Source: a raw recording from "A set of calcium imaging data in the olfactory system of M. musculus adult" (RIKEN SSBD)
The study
A collection of in vivo two-photon GCaMP recordings from the adult mouse olfactory system (sensory neurons, their axon terminals in glomeruli, and mitral/tufted cells), made to compare activity during different nasal airflows and during odors at several dilutions.

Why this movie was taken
It is one trial of a series with benzaldehyde or valeraldehyde under periodic or continuous airflow. This one is benzaldehyde 1:100 with periodic airflow, one artificial sniff per 0.6 s (odor, dilution and airflow inferred from file labels, the sniff period also from the series' signals). The cells are mitral/tufted cells, inferred to be dendrites in glomeruli; the GCaMP variant is not recorded. Both panels show the same 509 x 24 µm strip, 0.66 µm per pixel. Top: fluorescence in gray, fixed contrast. Bottom: dF/F against the mean of 47-52 s, 4 µm blur: black no change, red +30%, yellow +80%, white +150% or more, blue -25%, cyan -50%. There are 207 frames, 0.106 s apart, each the mean of 3 scans, covering 47.0-68.8 s of a 76 s recording. Odor times are not recorded; onset near 54 s is inferred from signals in sampled trials of the series. Motion and bleaching are not corrected, and detector offset is not subtracted.

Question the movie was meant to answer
Does fluorescence along the strip change during the recording, and if so where, when and in which direction, and does it relate to the sniff cycle or the inferred odor time?

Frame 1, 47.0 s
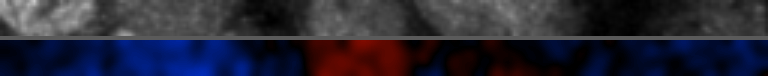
The strip crosses a row of olfactory glomeruli, where mitral and tufted cells spread their apical dendritic tufts to receive glutamate from sensory axons. In the mouse, each glomerulus collects axons from neurons expressing one odorant receptor, so neighbours can respond independently. Depolarization admits calcium into the tufts and brightens GCaMP, while periglomerular and short-axon cells inhibit tufts and sensory terminals. Airflow itself can drive sensory neurons, partly through their mechanical sensitivity, which differs between receptor types [PMC13116878], so artificial sniffs every 0.6 s may pace the network before odor. The experiment asks how benzaldehyde changes that activity.

About five tuft-filled domains are visible, probably separate glomeruli, divided by dim gaps where periglomerular cell bodies and other unlabelled tissue likely lie. I will number them from the end with the brightest tufts. Before the inferred odor time, the tufts are not uniformly quiet: the third glomerulus holds calcium about 10% above its own 47-52 s mean, the second lies about 12% below its mean, and the broad fourth is close to its own. These sizes are lower limits, since detector offset was not subtracted. Because each change fills much of a glomerulus, shared input to its tufts is a likely cause. The glomeruli may occupy different phases of the sniff cycle, but one frame cannot separate this from spontaneous fluctuation or slow drift.

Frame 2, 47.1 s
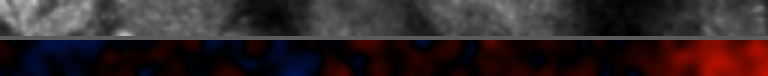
The glomeruli keep changing independently before the inferred odor time. Tufts in the fifth glomerulus go from slightly below their mean to about 15% above it, as expected if a burst of shared input depolarized them and let calcium in. Meanwhile calcium signal in the third falls back close to its mean and the second recovers to about baseline, so the tissue is not simply brightening everywhere.

All of this takes one frame, about a sixth of a sniff cycle. A rise this quick suits synaptic drive from sensory axons, and the third glomerulus's drop would need a fast GCaMP and brief calcium entry. The opposite directions fit glomeruli responding at different sniff phases, and make slow drift an unlikely explanation for the differences in the earlier frame. Uncorrected tissue movement could still contribute, especially at the strip's end. Repetition about every 0.6 s would support airflow pacing; two frames cannot show it.

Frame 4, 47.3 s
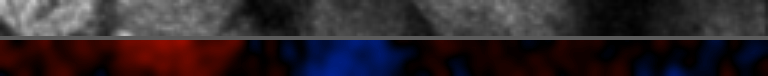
The glomeruli are peaking in turn: the third was high first, the fifth next, and now the second. Calcium in the second glomerulus's tufts climbs from near its mean to about 12% above it within one frame and holds there, filling the glomerulus up to its border with the dim gap. The first rises slightly alongside it, while the fifth falls back to its mean over two frames.

The third sinks to about 9% below its mean. Inhibition from periglomerular or short-axon cells could contribute, but this may simply be the trough between sniff-driven bursts, since the 47-52 s mean includes the peaks.

Staggered timing probably reflects differences in when sensory input arrives and how local inhibition shapes it. The tufts keep their positions while whole glomeruli change, which weakens tissue movement as an explanation. The fourth stays near its mean, so pacing, if present, is uneven. Only about half a sniff cycle has been seen, so periodicity remains untested.

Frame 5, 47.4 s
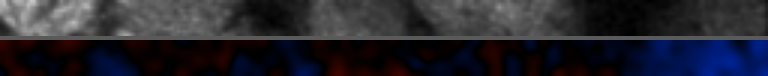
The fifth glomerulus is now sinking toward its trough: calcium in its tufts drops within one frame from about its mean to about 10% below, roughly 0.3 s after its peak. The third, which peaked first and dipped first, is already back at or slightly above its mean, so the falls follow the same order as the peaks. A half-cycle of about 0.3 s is what a 0.6 s sniff would produce, which strengthens the case for airflow pacing. If that is right, the third should peak again within a frame or two.

Calcium in the second glomerulus returns to about its mean as its brief burst of input probably ends and calcium is cleared. The first and fourth stay near theirs. The fifth's fall is probably input lapsing between sniffs, with local inhibition possibly deepening it. The dimming also reaches into the neighbouring gap, perhaps through out-of-focus neuropil, and at this dim end slight tissue movement remains possible.

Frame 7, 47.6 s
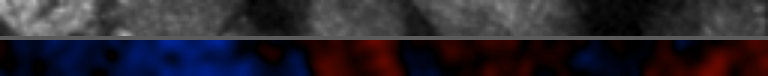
The glomeruli are starting a second round in the same order, the best evidence so far that airflow paces them before the inferred odor time. Calcium in the third's tufts rises first, to about 8% above its mean, and holds. The fifth bottoms out at about 16% below its mean and, one frame later, rebounds to about 5% above it, still climbing, while the second lies about 9% below. This nearly restores the opening pattern, about 0.6 s later.

Each sniff probably drives sensory axons to release glutamate onto the tufts, with a delay characteristic of each glomerulus. The second's dip could reflect lapsed input, local inhibition or both. Breathing-linked tissue movement could also repeat, though the tufts stay in place while neighbours change in opposite directions. In sibling trials with continuous airflow this rhythm is absent before odor, so pulsed airflow is its likely source. One repeat is not yet a rhythm here; the second should peak next.

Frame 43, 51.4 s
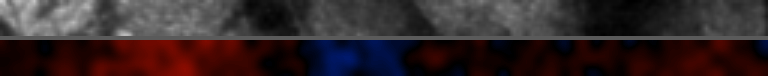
Airflow still appears to pace the glomeruli about six sniffs later, with a stable sequence: the third's tufts peak first, the fifth about 0.2 s later, and the second about 0.1 s after that, as the third fall 6-8% below their mean. This bears out the predicted order. The pattern recurs after roughly 0.6 s at similar amplitude, so the tissue shows no sustained shift before the inferred odor time.

The fifth swings most, sinking to about 15% below its mean and rebounding in two frames to about 15% above. Synchronous glutamate release onto the tufts would explain the quick rise, with calcium clearance and GCaMP unbinding slowing the fall. The first peaks almost in step with the second, less than half a frame later, and the fourth oscillates weakly, near the fifth's phase.

Stable phases suggest glomerulus-specific input delays. Mutual inhibition could sharpen the near-opposition of second and third, but latency alone may suffice. The whole glomeruli change without the tufts shifting sideways, so movement is an unlikely source, though focus cannot be checked.

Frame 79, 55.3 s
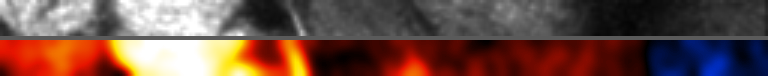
An odor response, presumably to benzaldehyde, now overrides the sniff rhythm in two glomeruli. Calcium in the first's tufts jumps to roughly 40% above its mean in one frame at 54.8 s and peaks near 60% at 55.1 s. The second follows a frame later and climbs to about 140% at 55.3 s, with its brightest parts at 150% or more, far beyond its earlier swing of about 12% either way. Before odor the two peaked almost together; now the first leads by about 0.2 s. Differences in receptor sensitivity, recruitment of sensory axons or local inhibition could explain this.

The other glomeruli are affected too. The fifth's swing shrinks to about half, between 6% above and 8% below its mean, and the third hovers near its mean before a small peak, so both lose drive or gain inhibition while their neighbours are excited. The fourth rises by about a fifth, then partly subsides. Sibling valeraldehyde trials barely engage the first, which supports an odor-specific response rather than a general effect of the onset.

A thin process in the gap beside the third, probably a mitral or tufted dendrite, brightens with the first and before the second, so its input may come from a glomerulus outside the strip. A compact spot at the second's edge, possibly an external tufted cell, also rises early, and another lights up between the third and fourth. Whether the large responses follow later sniffs is untested.

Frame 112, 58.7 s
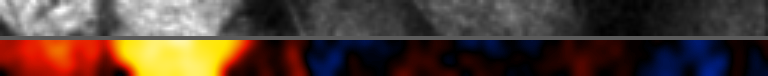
The odor response has settled from an onset surge into a sustained response paced by sniffs. Calcium in the second glomerulus's tufts has fallen from about 140% above its mean to a range of about 70-100%, while the first's peaks have declined from about 60% to about 40%, with troughs near 15-20%. Both still swing within each sniff, which answers whether they follow later sniffs, and the first now leads the second by nearly 0.2 s, so the lead it gained at odor onset persists.

The thin dendrite and the compact spot at the second's edge have nearly returned to baseline, so their response was mainly an onset burst. Receptor adaptation, depression at sensory terminals or growing presynaptic inhibition could explain these declines. Bleaching alone fits poorly, because the dendrite and spot fade far faster than the glomeruli.

The third and fifth were damped early in the odor and are now regaining their rhythm. The third's peaks stayed near its mean until about 57 s and have returned to about 10% above it, but its troughs reach 12-13% below, deeper than before odor. The fifth's swing has grown back from about half its size to nearly its pre-odor range. The fourth has fallen from its early rise to around baseline but now swings about 9% either way, more than twice its earlier rhythm. Odor has therefore strengthened the fourth's sniff coupling while briefly weakening the fifth's; lateral inhibition or altered sensory drive could explain the damping. In other work, suppression of mitral and tufted calcium usually accompanied reduced glutamate input [PMC8059884].

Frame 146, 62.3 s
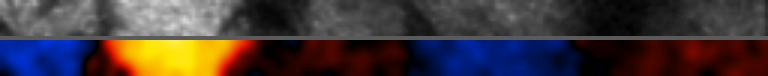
An abrupt change at about 60.7 s has moved the glomeruli into a new, divergent state, probably because the odor ended. Until 60.5 s the sniff-paced odor response continued, with the first slowly declining. Then calcium in the third's tufts surges to about 40% above its mean at 60.9 s and the fifth's leaps from about 12% below to over 40% above within two frames, while the first sinks below its mean and the second stops swinging. In sibling trials with continuous airflow, where the 0.6 s rhythm appears only with odor, it also stops near 60.5 s, which supports odor offset at that time.

By 62.3 s the first glomerulus lies about 12-15% below its mean for the whole sniff. The second still holds roughly 70-85% above its own, with its rhythm cut from about 15% to 2-3% either way. Airflow still drives the fifth, which reaches about 45% above its mean each sniff, about three times its pre-odor peak. The third's surge is waning, but it still swings, staying above its mean even at its troughs, and the fourth cycles about 5-15% below its own.

The first's fall could be post-excitatory suppression from local inhibition or depressed sensory terminals. The surges in the third and fifth, both damped earlier by odor, look like a rebound: release from inhibition, recovery of sensory drive or an off-response could each produce them. The second's tonic calcium could reflect lingering odor, prolonged firing or slow clearance. The opposite shifts, and their repetition in another benzaldehyde trial, argue against bleaching or a chance focus change.

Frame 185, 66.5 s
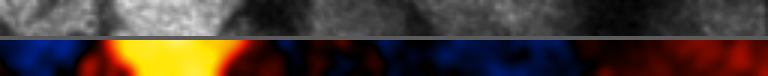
The network is holding its divergent state, and the second glomerulus's tonic calcium now looks actively maintained. Its tufts stay about 75-90% above their mean throughout the sniff, no lower than four seconds ago, which makes slow clearance, one of my earlier explanations, unlikely. The fifth's calcium falls within a frame or two, so GCaMP in this tissue can report faster decay, and the second's earlier 140% argues against saturation. Prolonged firing is probable. A faint sniff rhythm survives in the second, only 3-4% either way against 12% before odor, so airflow-driven input still reaches it but adds little. Lingering odor that keeps sensory axons releasing glutamate would fit: in other work, glutamate signals onto mitral and tufted cells can be tonic or decay slowly after odor [PMC8059884]. Recurrent glutamate among tufts is less favoured, since slice recordings found no chemical synapses between tufted cells of one glomerulus [PMC8664379], though spillover or intrinsic persistence remain possible.

The first glomerulus has partly recovered, to about 3-10% below its mean, and a weak sniff rhythm has returned, as expected if post-excitatory suppression is wearing off. Airflow still paces the others: the third peaks at about 10% above its mean, then the fifth swings from about 10% below to nearly 30% above. The fifth's peak has fallen from about 45% and the third's surge has faded, so both are drifting back toward their pre-odor rhythm, while the fourth still cycles below its mean.

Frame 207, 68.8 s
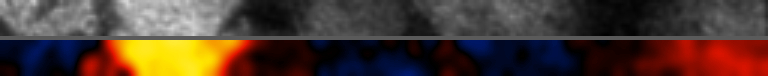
The network ends the movie still split: the second glomerulus remains tonically active while airflow paces its neighbours. The second's tufts hold about 78-90% above their mean through each sniff with a swing of only 3-4% either way, less than a third of their pre-odor swing of about 12%, which should show if it simply added to the tonic signal. Lingering odor that keeps sensory axons releasing glutamate continuously would fit, as would persistent activity within the glomerulus. Sibling valeraldehyde trials leave no such plateau, so the persistence depends on the odor and is not a general drift of the tissue.

The third glomerulus has regained a trough below its mean: its tufts reach about 7% above, then 3-4% below, close to their pre-odor rhythm. The fifth follows, rising from about 11% below to 31% above in two frames; its peaks, 25-31% over the last few sniffs, are no longer clearly declining and remain about twice their pre-odor size. The fourth troughs with it, suggesting similar input delay. The first remains within a few percent below its mean, so its suppression has nearly gone. Airflow timing outlasts the odor-triggered change, but without recorded offset the cause remains open.

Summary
In each glomerulus, sensory axons release glutamate onto mitral and tufted cell tufts, and calcium entry brightens GCaMP. Before the inferred odor response (47.0 to about 54.7 s), airflow paced the tufts every 0.6 s, by about 3-15% either way. The third glomerulus peaked first, then the fourth (weakly) and fifth, then the second and first almost together.

From 54.8 s an odor response, presumably to benzaldehyde, began in the first glomerulus (about +40%, then 60%) and, a frame later, in the second (about +140%). The fourth rose by about a fifth, while the fifth's rhythm was halved and the third's peaks shrank. By 58.7 s the first and second had declined but still followed sniffs, the third and fifth had regained their peaks, and the fourth swung more than before odor.

At about 60.7 s the pattern changed abruptly. The third surged to about +40% and the fifth to over +40%, the first sank below its mean, and the second lost most of its sniff modulation while staying tonically raised. By 62.3 s the first lay 12-15% below its mean. At 68.8 s the second remained about 80% up, the first had nearly recovered, the third was close to its pre-odor rhythm and the fifth still swung about twice as high as before odor.

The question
Yes: fluorescence changes along the strip, and direction depends on the glomerulus. The movie answers clearly for where and when, partly for cause. A stable 0.6 s rhythm with a fixed phase in each glomerulus runs from 47 s; it is absent before odor in sibling trials with continuous airflow, so pulsed airflow drives it. Selective excitation begins at 54.8 s, strongest in the second, with early damping of the third and fifth. A second transition at about 60.7 s brings rebound in the third and fifth, suppression of the first and lasting excitation in the second. A repeat benzaldehyde trial shows the same sequence, and with continuous airflow the odor-linked rhythm stops near 60.5 s, so odor offset is the likely trigger. Valeraldehyde trials excite the first and second little, which supports odor specificity. Odor times were not recorded, there is no blank trial, and focus changes cannot be excluded, so benzaldehyde as the cause and the exact offset remain inferred.

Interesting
1. The second glomerulus stays active with only a faint sniff rhythm after 60.7 s, when odor probably ended. Lingering odor with tonic sensory glutamate, or persistent activity within the glomerulus, could sustain it; tonic and slowly decaying glutamate input is known in other work [PMC8059884], while synaptic excitation between tufted cells was not found in slices [PMC8664379]. The change is clear, its cause uncertain. Recording odor concentration and sensory terminal calcium, or briefly silencing the axons, would separate these.

2. The third and fifth glomeruli are damped at odor onset and overshoot at probable offset, just as the first turns from excitation to suppression. Release from inhibition, recovering sensory input or an off-response are possible. I am confident of the changes, which recur in a repeat trial, but unsure of a link between glomeruli. Imaging sensory terminals with and without locally blocked GABA receptors would test it.

3. Before odor the first and second peak within 0.04 s of each other; during odor the first leads by nearly 0.2 s, in this trial and a repeat. Odor may shift phase through receptor sensitivity or local inhibition, though slower calcium decay in the strongly excited second could also delay its peaks. My confidence in the shift is high and in the mechanism low. Faster imaging of axons and tufts across dilutions would test it.

